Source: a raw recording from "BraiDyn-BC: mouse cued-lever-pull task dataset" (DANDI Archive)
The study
Wide-field calcium imaging of mouse dorsal cortex was combined with behavioural measurements over 15 sessions, as 25 water-restricted, head-fixed mice learned to pull a lever with the right forelimb within 1 s of a tone and hold it for water. The collection was made to relate cortex-wide activity to movement and to changes in behaviour during learning.

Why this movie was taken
It is one excerpt of many, not chosen for its content: training day 11, awake male VG1-GC#61 (VGluT1-Cre::Ai162, GCaMP6s in excitatory neurons), imaged through the intact skull. Left panel: blue-excited fluorescence, fixed contrast. Right panel: blue minus violet dF/F, reducing blood-flow signals (some remain on vessels), against each pixel's 25th percentile in the clip; black -4.0%, white +21.4%. Signals are population activity, not single cells. Olfactory bulbs top, visual cortex bottom, left hemisphere left. 199 frames, 0-59.4 s, about 0.3 s apart, each averaging 9 raw frames, so faster changes are blurred. Spatial scale not recorded. Tones (0.2 s): 3.8, 10.2, 17.6, 22.7, 29.9, 37.5, 45.4, 52.7, 59.4 s; water: 10.7, 23.2, 30.6, 38.4, 46.3 s; the other four pulls were too short. Lever pulls, licks and body movement were also logged.

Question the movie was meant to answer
Does activity in dorsal cortex change around tones, pulls, licking and water, and if so where and when, and does it differ between rewarded and unrewarded trials?

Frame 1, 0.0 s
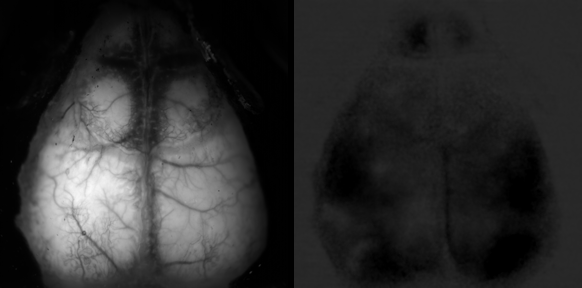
The dorsal cortex of this awake mouse is a pair of connected sheets: frontal motor areas behind the olfactory bulbs, limb, trunk and whisker somatosensory areas further back and to the side, retrosplenial cortex along the midline, and visual cortex at the rear. Its glutamatergic neurons carry GCaMP6s, which brightens as calcium enters during spiking, so each patch reports the summed activity of many cell bodies and their processes, smoothed by the sensor's slow decay. In other work, tones, limb movement and licking recruit overlapping areas through thalamic input, corticocortical and callosal links, and arousal. The experiment asks which areas respond as a trained animal hears a tone, pulls with the right forelimb (driven largely by left motor cortex) and drinks, or fails to earn water.

The cortex is now relatively quiet, almost 4 s before the first tone. Most of it sits near its low baseline, while lateral, probably somatosensory, cortex on both sides, posterior cortex and the bulbs, the left more strongly, lie below it. This rough bilateral symmetry fits a shared low-activity state, though imperfect blood correction could contribute, as the dark line along the midline sinus suggests. The raw fluorescence mainly shows vessels, expression and illumination, so its brighter left side is not evidence of greater activity.

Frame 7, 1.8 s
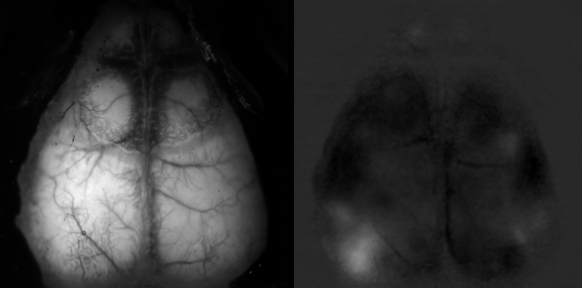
Posterior cortex becomes active about 2 s before the first tone, so this activity cannot be a response to it. Excitatory populations in posterolateral cortex, probably lateral visual areas, brighten on both sides by 0.3 s and partly fade by 0.9 s. A weak rise then spreads through the somatosensory and parietal regions, peaking near 1.2 s, with paired patches further lateral, closer to auditory cortex. By 1.8 s the left posterolateral population is much stronger, while the right patch has faded and frontal and lateral somatosensory cortex have dropped below baseline.

Early bilateral timing suggests shared thalamic or callosal drive; the later left bias suggests more local recruitment. Spontaneous activity, small movements or visual input could all contribute, and the frames cannot separate them. The left bulb recovers from its dip independently of this rise, perhaps with breathing or sniffing. Surface vessels darken from 1.2 s, so residual blood-volume change may deepen the frontal drop, but it does not readily explain the focal posterior patches.

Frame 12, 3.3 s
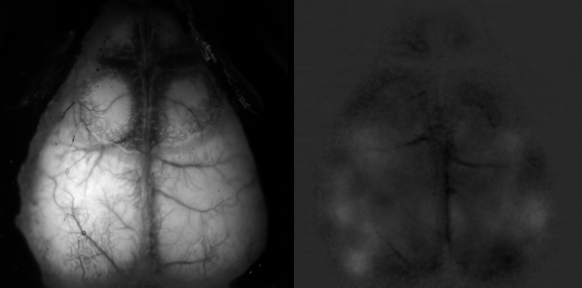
Activity in lateral somatosensory cortex, probably its whisker and mouth territories, drops and then rebounds before the tone. The drop deepens on both sides by 2.1 s, is largest on the left at 2.4 s, and has nearly gone by 3.0 s. A signal below baseline means that excitatory neurons are less active than usual here, perhaps because thalamic drive has fallen or local inhibition has risen; GCaMP cannot tell these apart. The focal, rapid recovery fits neural activity better than slow blood-volume change, though some residual contamination is possible.

The left posterolateral population declines gradually, as expected from waning firing plus slow sensor decay, while its weaker right counterpart persists to 2.4 s and then fades. By 3.3 s, weak activity appears in left anterior somatosensory cortex and in paired far-lateral patches, perhaps at the somatosensory–auditory border. Both bulbs dip most at 3.0 s and mostly recover by 3.3 s, offset from the cortical dip. Since the tone comes at 3.8 s, this renewed activity is spontaneous, movement-related or possibly anticipatory.

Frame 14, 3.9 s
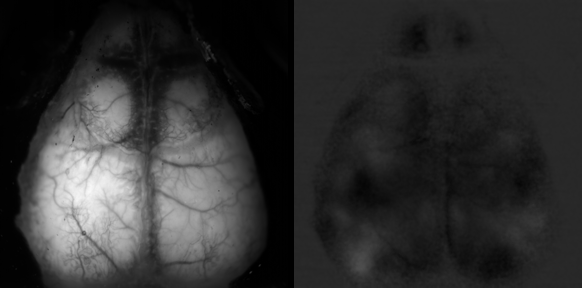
Dorsal cortex shows no clear excitatory response to the tone yet; around its onset, activity mostly falls. By 3.6 s both frontal motor regions dip, the right more deeply, and they partly recover by 3.9 s, although a left medial strip stays low. The paired far-lateral patches fade steadily from before the tone, so they were not the start of an auditory response. The left posterolateral population outlasts them but weakens.

At 3.9 s excitatory neurons in left lateral somatosensory cortex, probably whisker territory, fall sharply below baseline, while the right side, already low at 3.6 s, remains so. Activity just in front, in left anterior somatosensory cortex, persists faintly. The drop could reflect inhibition or lost thalamic drive, perhaps with a change in whisking, but resembles the earlier pre-tone dip, so the tone need not have caused it. Both bulbs dip again, possibly with sniffing. GCaMP6s rises slowly, and this frame captures at most the earliest post-tone period.

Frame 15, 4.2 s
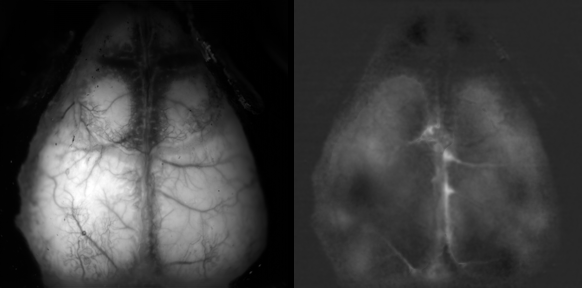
Dorsal cortex now responds within about 0.4 s of the tone: excitatory populations in both frontal motor areas and anterior somatosensory cortex rise together, most strongly in left anterior somatosensory cortex, where weak activity already preceded the tone. Paired far-lateral patches, perhaps near auditory cortex, brighten again. The lever log places this trial's pull, which will be too short, at 4.4 s, at the end of this frame or just after it. The first rise therefore fits tone-evoked thalamic drive, arousal and preparation better than feedback from the pulling limb, and its bilateral pattern suggests more than right-forelimb control.

The rise is not uniform: left lateral somatosensory cortex, part of right posterior cortex and the bulbs remain low, and the left medial frontal strip lags its surroundings.

The sagittal sinus and its tributary veins brighten most, but vessels contain no GCaMP neurons. Uncorrected fluorescence rises about 26% over the sinus and 6–8% over responding cortex nearby, so blood there suddenly absorbs less light. The veins may be squeezed or displaced as the animal braces, which would be faster than neurovascular dilation, and this may inflate the diffuse part of the rise.

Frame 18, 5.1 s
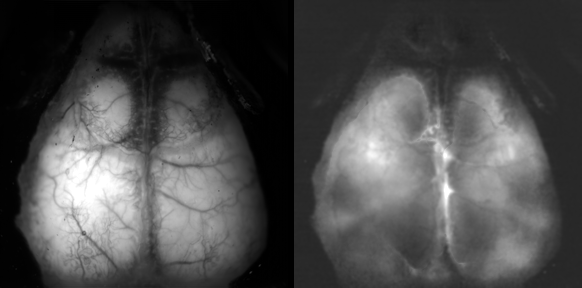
Excitatory populations across both hemispheres now join a strong, sustained response, which grows fastest by 4.5 s and slows toward a plateau by 5.1 s. Lateral frontal motor and anterior somatosensory cortex lead. By 4.8 s paired foci, probably forelimb or mouth territory, stand out, stronger on the left, while medial parietal and trunk–hindlimb regions form broader patches. The lever is held from 4.4 to 5.2 s, so this order fits motor drive joined by sensory feedback from the pull and posture. Licking cannot have started it: the spout is touched only from 4.9 s, after most of the rise, and no water came. Some left bias suits a right-forelimb action, but the bilateral spread, with body movement well above the session average, implies whole-body action and arousal.

Medial frontal and retrosplenial-adjacent cortex rise less, and left whisker cortex recovers from its dip but lags its neighbours, so recruitment remains regional. Right posterior, probably visual, cortex reverses from below baseline to clear activity by 5.1 s, later than the frontal rise. The sinus peaks near 4.8 s, but its side veins stand out less as the tissue brightens, supporting a neural contribution to the rise.

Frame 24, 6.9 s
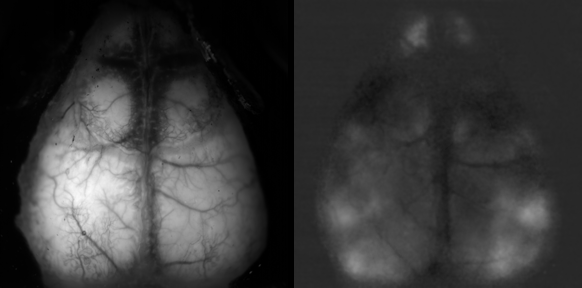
The movement-related response is ending, and the remaining excitatory activity shifts from frontal and limb cortex to posterior cortex and the bulbs. The left anterior somatosensory focus, probably forelimb territory, stays strong until 5.4 s and fades fastest between 5.7 and 6.6 s, at a pace compatible with falling motor and sensory drive plus GCaMP6s decay. Lateral frontal cortex then drops below baseline on both sides.

Paired posterolateral populations instead peak around 6.0–6.3 s and narrow to focal patches. Left visual cortex brightens late, joining the already active right side, so this is new recruitment as well as slow decay. Visual input, whisking or a change in arousal after the failed pull are possible causes. The bulbs rise from 5.7 s, the left more strongly, perhaps with sniffing.

The sinus and veins reverse from bright to dark by 6.3 s, so residual blood-volume change may deepen the frontal undershoot, but it does not readily explain the persistent focal patches.

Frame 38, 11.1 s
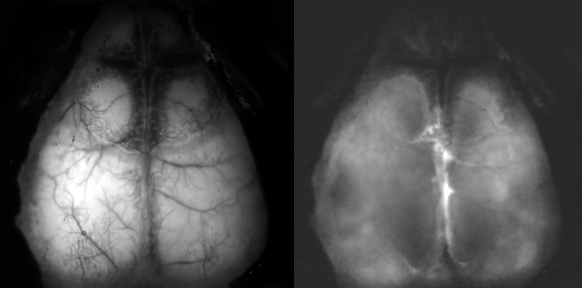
Before the tone at 10.2 s, dorsal cortex splits into opposing territories. Medial frontal populations rise on both sides at 7.5 s; by 8.4 s visual cortex is strongly active, especially on the left, while limb and trunk somatosensory cortex falls well below baseline. Both extremes weaken through 9.6 s, and the bulbs reverse from high to low. The load sensor is almost silent from 6 to 10 s, so this fits stillness between trials, with less somatosensory drive and more visual or internally generated activity; residual blood signal could exaggerate the drop.

After the tone, the somatosensory deficit is gone by 10.5 s, and anterior somatosensory and frontal populations already stand about 5% above baseline. This coincides with the start of the pull (10.6 s) and comes too early for water at 10.7 s to have started it. By 11.1 s lateral frontal and somatosensory populations rise further on both sides, while medial frontal and posteromedial areas and a left lateral patch lag. Pull (lever held until 11.4 s), posture and arousal probably drive this; no spout contact is registered after this water, so licking has no recorded part in it. The sinus brightens again, as on the unrewarded trial, favouring a movement-linked vascular effect over a reward signal.

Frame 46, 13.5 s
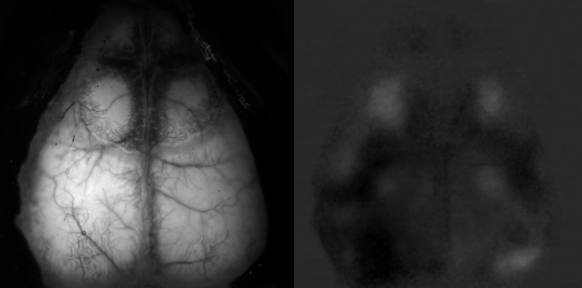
The rewarded response follows much the same course as the unrewarded one: frontal activity gives way to somatosensory and posterior activity, then most of the cortex shuts down. Right limb and trunk somatosensory populations strengthen by 11.4 s, as the lever is released. By 12.0 s both hemispheres carry a band running from this territory into posterolateral cortex, while frontal activity declines and the bulbs switch on, the left more strongly. Sensory feedback from posture or limb release, with sniffing, may sustain this stage; the earlier failed trial shows that water is not required for it.

Frontal cortex is below baseline by 12.6 s, and the fastest collapse reaches somatosensory and left visual cortex by 13.2 s, while a right visual focus persists. At 13.5 s paired lateral frontal populations abruptly reactivate, to about 3%, as the surrounding cortex stays low. No spout contact, pull or clear body movement is registered then, so overt licking is an unlikely cause; motor preparation, a facial movement the sensors miss, or spontaneous callosal and thalamic drive are possible. The sinus had lost most of its brightness by 12.0 s, so a venous surge does not explain these foci.

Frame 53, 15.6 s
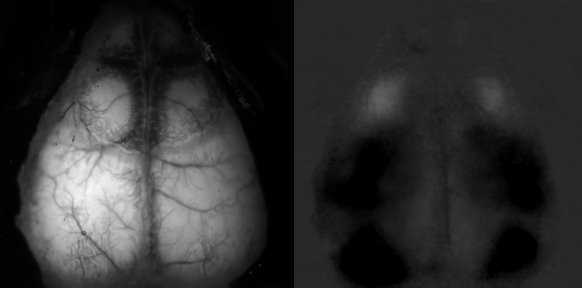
Visual cortex now switches on and off in one brief bilateral burst, with no tone, pull or water delivery near it and an almost still body. After weakening through 14.1 s, posterior populations in both hemispheres surge at 14.4 s, most strongly on the right, which reaches about 19%, and by 14.7 s they form a ring around a less active core. Lateral frontal populations, which had dimmed, peak one frame later at about 9% on the left and 7% on the right. By 15.0 s most of the visual burst has gone. The ring probably covers higher visual areas around primary visual cortex; shared thalamic, callosal or arousal-related drive could recruit both sides, and the frontal peak suggests that the event reaches beyond vision. An eye movement is possible too. The uncorrected fluorescence shows the same burst, so blood correction does not create it.

The core falls below baseline first, and by 15.6 s visual and lateral somatosensory cortex are both deeply suppressed on each side, perhaps through inhibition or lost thalamic drive. The lateral frontal populations outlast the visual ones, so this later part probably has a drive of its own. No spout contact is registered, so it is not evidence of licking.

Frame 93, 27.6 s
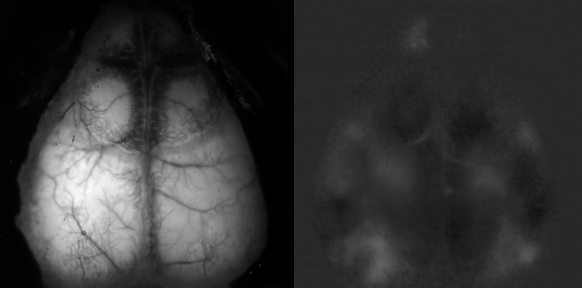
Dorsal cortex passes through a spontaneous frontal event, a failed trial and a rewarded one. At 15.9 s both lateral frontal areas flare, the left to 14%, as strongly as in a trial, and fall silent by 16.5 s. No pull or spout contact is registered, so this is probably covert preparation, facial movement or internal drive.

After the 17.6 s tone the lever is only touched, at 17.8 s. Lateral frontal, anterior somatosensory and left whisker populations peak together near 18.9 s, left whisker cortex reaching 12%, while trunk–hindlimb cortex reaches only 8%. This fits facial more than postural engagement. Activity shifts to posterolateral patches by 19.5 s and ends by 20.4 s. Limb cortex then sinks, and at 21.9 s visual cortex bursts on both sides, fading before the next tone.

By 23.4 s, 0.7 s after that tone and 0.2 s after water, lateral frontal and anterior somatosensory populations are strongly active; GCaMP6s is too slow for water alone to explain this. The lever is held until 25.2 s, and paired medial somatosensory foci, probably trunk–hindlimb, stay active, the right peaking at 24.0 s and the left at 25.5 s, which suggests sustained postural feedback. Left whisker cortex is now weak. The bulbs reverse from low to high by 24.9 s. The sinus stays bright until 25.8 s, so venous effects overlap. Most activity fades by 27.6 s, leaving posterolateral patches and the left bulb.

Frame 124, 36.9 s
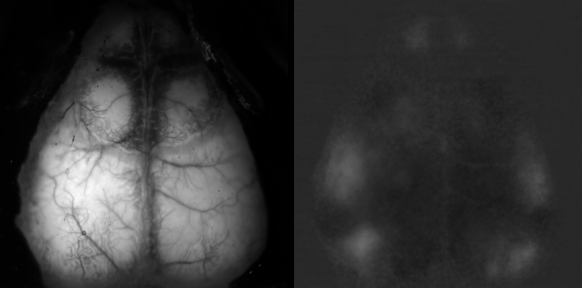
Dorsal cortex completes another rewarded trial, but this response has two peaks and lasts longer. At 30.0 s, 0.1 s after the tone, activity is still weak; by 30.9 s lateral frontal and anterior somatosensory populations are strongly active on both sides, as the lever is pulled from 30.4 s. They ease by 31.8 s, then right trunk–hindlimb and left limb somatosensory populations surge, the right peaking at 32.4 s and the left at 33.0 s. Licking, registered from 30.8 to 32.5 s, is already ending, while the lever is released at 32.8 s and body movement is at its highest so far, so a change of posture around release explains this second peak better than a new bout of licking. The sinus brightens again too, so vascular effects may add to it.

Activity then moves from frontal to somatosensory cortex and the bulbs, which are strongest near 34.2 s, and mostly ends by 35.1 s.

By 36.9 s, before the next tone, lateral somatosensory cortex, including left whisker territory that lagged during the response, is active alongside posterolateral patches, while medial cortex is quiet. Whisking in an otherwise still animal could explain this. Visual dominance is therefore not the only between-trial state.

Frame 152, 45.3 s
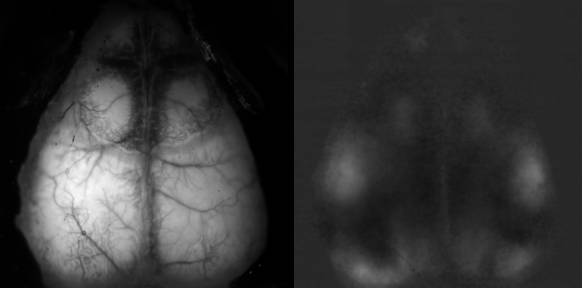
Dorsal cortex runs through a fourth rewarded trial, then enters a between-trial state dominated by presumed whisker cortex. By 37.8 s, 0.3 s after the tone and 0.4 s before the pull, anterior somatosensory populations are already rising on both sides; by 38.4 s, just as water arrives, lateral frontal cortex has joined them. Tone, preparation and arousal, not drinking or feedback from the pull, must have started this. Paired trunk–hindlimb foci strengthen by 39.6 s while the sinus dims sharply, opposite changes that support a neural origin for the foci, probably postural or limb feedback. The sinus then brightens again at 39.9–40.5 s, around a second lever contact and strong body movement, as the foci peak and the bulbs switch on.

Frontal activity has largely ended by 41.1 s; the trunk–hindlimb foci outlast it to 42.6 s, when left whisker cortex is below baseline. Posteromedial visual or retrosplenial populations then switch on by 43.8 s.

At 45.3 s, just before the next tone, both lateral somatosensory territories are strongly active, with faint paired frontal patches and posterior activity around a suppressed left core. Whisking could engage this sensorimotor network while the body is still. The lateral pattern resembles that at 36.9 s, but this territory was low before the first tone, so it is not a fixed anticipatory signal.

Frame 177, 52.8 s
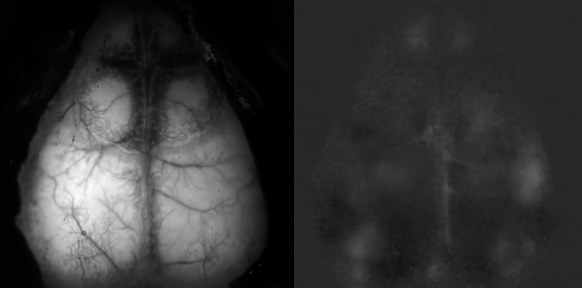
Dorsal cortex completes a fifth rewarded trial, switching from presumed whisker cortex to frontal and limb networks after the tone. Somatosensory populations are rising by 45.9 s, just before the pull at 46.1 s; by 46.5 s, 0.2 s after water, lateral frontal and anterior somatosensory populations are active on both sides. The sinus is at its brightest of this interval, so the medial part of this signal is least trustworthy.

By 47.7 s, as the lever is released and licking ends, limb and trunk foci and right visual cortex are strong although the sinus has faded. Left whisker cortex, so active before the tone, now lies well below its neighbours, perhaps because whisking stopped or inhibition rose. Frontal activity then wanes while the sinus brightens again, briefly, near 48.0 and 49.8 s. At 50.4 s the paired trunk–hindlimb foci persist between suppressed whisker and posterolateral visual territories. Body movement stays at or above the session average until 52 s, long after the pull, so these foci probably reflect posture or limb feedback; they have mostly faded by 51.9 s.

At 52.8 s, 0.1 s after the next tone, right lateral somatosensory and left posterolateral populations are active. This one-sided pattern has no clear link to the tone, and the sinus is brightening again, perhaps as movement begins.

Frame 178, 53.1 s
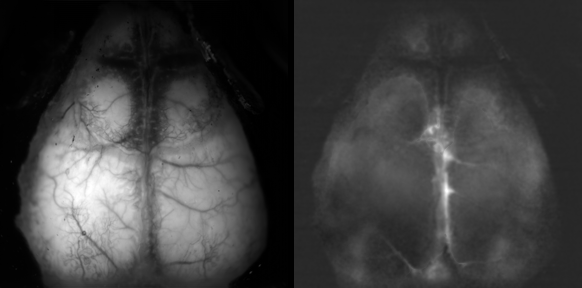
Within 0.4 s of the tone, dorsal cortex switches from its patchy, one-sided state to a broad response shared by both hemispheres. Excitatory populations in lateral frontal and somatosensory cortex rise together, while medial frontal cores lag on both sides and much of posteromedial cortex stays low. The right lateral somatosensory focus rises a little further and its left counterpart follows, still weaker, so the focus stands out less because the cortex around it has been recruited. The left posterolateral patch is unchanged. Shared thalamic or callosal drive, with arousal and preparation or execution of the pull, which is registered from 53.1 s, is therefore probably added to the earlier local activity rather than replacing it.

The sagittal sinus and its tributaries brighten far more than the tissue, supporting the earlier hint that movement was starting; squeezed or displaced veins may inflate the diffuse medial rise, but less readily explain the lateral changes.

This pull will earn no water, yet the onset resembles the first failed trial at the same delay and the early stage of rewarded ones, so it does not by itself reveal the outcome.

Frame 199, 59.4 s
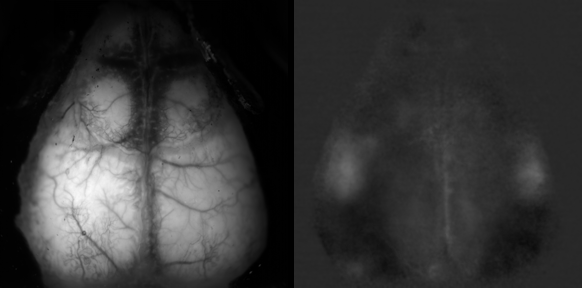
Dorsal cortex completes this failed trial quickly, then returns to its presumed whisking state. By 54.0 s, 1.3 s after the tone, lateral frontal and somatosensory populations are strongly active on both sides, while left whisker cortex and posteromedial areas lag. The lever is released at 54.4 s after one brief spout contact. By 55.2 s frontal activity has largely ended and the sinus has dimmed, yet paired limb–trunk foci and the bulbs stay active, so sensory feedback and sniffing probably outlast the motor drive without any water.

Nearly all of this is gone by 56.4 s, 3.7 s after the tone. At half height the response lasts about 2.0 s, like the other failed ones and the first rewarded one (1.7–2.0 s), all with the lever held 1.3 s or less. The four rewarded trials with holds of 1.7–2.4 s lasted 3.3–3.9 s. The length of the action and of licking may therefore set response duration, rather than reward as such.

From 57.3 s both lateral somatosensory territories switch on and strengthen, the left one having been suppressed during the response, while posterolateral cortex falls below baseline and the body is almost still. Whisking with local inhibition or reduced visual drive could explain this. The final tone arrives at 59.4 s, too late for its response to be seen.

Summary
Excitatory populations across this mouse's dorsal cortex alternate between patchy, variable states between trials and a broad, bilateral response to each trial, probably coordinated by thalamic, callosal and arousal drive. Shared fluctuations of the two hemispheres, largest near the midline, are known from other widefield work [PMC6510533]. Starting from a quiet cortex at 0.0 s, eight responses follow eight tones: about 4.2–6.5, 10.5–13, 18–20, 23.1–27, 30.3–35, 37.8–42, 46–51 and 53–56 s. Lateral frontal and anterior somatosensory cortex usually lead. Limb–trunk somatosensory foci, posterior cortex and the olfactory bulbs often persist or peak later, as expected if feedback from the body and sniffing outlast motor drive.

Between trials, visual populations rise while limb cortex sinks (about 8.4 s), burst on both sides for under a second (14.4, 21.9 s), or give way to lateral, presumably whisker, cortex (36.9, 45.3 and 59.4 s). Paired lateral frontal populations also fire between trials (13.5–16.2 s) without any registered lick or pull. The sinus brightens at each onset, by up to about 44% in uncorrected fluorescence, so diffuse medial signals are less trustworthy than lateral foci.

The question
Yes for where and when; only partly for why. Lateral frontal and somatosensory areas rise within about 0.4–0.5 s of each of the eight tones whose responses fit in the clip. Where the pull came late (0.7 s after the tones at 37.5 and 45.4 s), cortex was already rising at 37.8 and 45.9 s, before lever and water, so feedback from the pull or drinking does not start it. Rewarded and failed onsets look alike. Four rewarded responses last 3.3–3.9 s at half height; the three failed ones and the first rewarded one last 1.7–2.0 s. Across the eight, duration follows lever hold (r = 0.86) and licking (r = 0.85), and the short rewarded trial had a 0.8 s hold and no registered lick, so reward is not shown to lengthen the response.

Lever movement alone is a weak driver. In two other clips of this mouse (days 10 and 15), 28 pull bouts away from a tone raised lateral frontal signal by a median 0.8 percentage points, against 10.3 for 13 cued pulls across the three clips; trunk–hindlimb rose 3.6 against 12.4. One uncued bout with licking matched cued ones, so tone, licking and vigour remain entangled. No tone here went without a lever contact, and frames 0.3 s apart blur finer order.

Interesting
1. Presumed whisker cortex often opposes limb cortex. The left territory is low or lags during several trials (4.2, 23.7, 47.7, 54.0 s), yet both sides are active at 36.9, 45.3 and 59.4 s, when the body is still. In the one trial with only a touch of the lever (17.6 s), left whisker cortex instead gave its strongest signal, 12%, and trunk cortex its weakest. Sustained pulling may suppress whisking or whisker input, or local inhibition may divide these networks. Confidence is moderate for the pattern and low for the cause; test with whisker video, area mapping and interneuron imaging.

2. The bulbs peak 0.6–3.0 s after lateral frontal cortex in all eight trials, with or without reward, and they also follow frontal signal in the day 10 and day 15 clips. Bulb output neurons lock to the sniff rhythm even without odour [PMC7378796], so a change in sniffing after the action could drive this. Confidence is moderate for timing and low for mechanism, since motion or blood signal could contribute; test with respiration recordings and nostril occlusion.

3. Limb cortex falls more than 2% below baseline repeatedly until about 23 s and never after that, and no spout contact is registered between 5.1 and 23.0 s, even after water. The animal may have moved from a less to a more engaged state, ending the visual bursts as well. Confidence is low because one transition could be chance or slow drift; test with pupil and face video, the violet channel and longer clips.

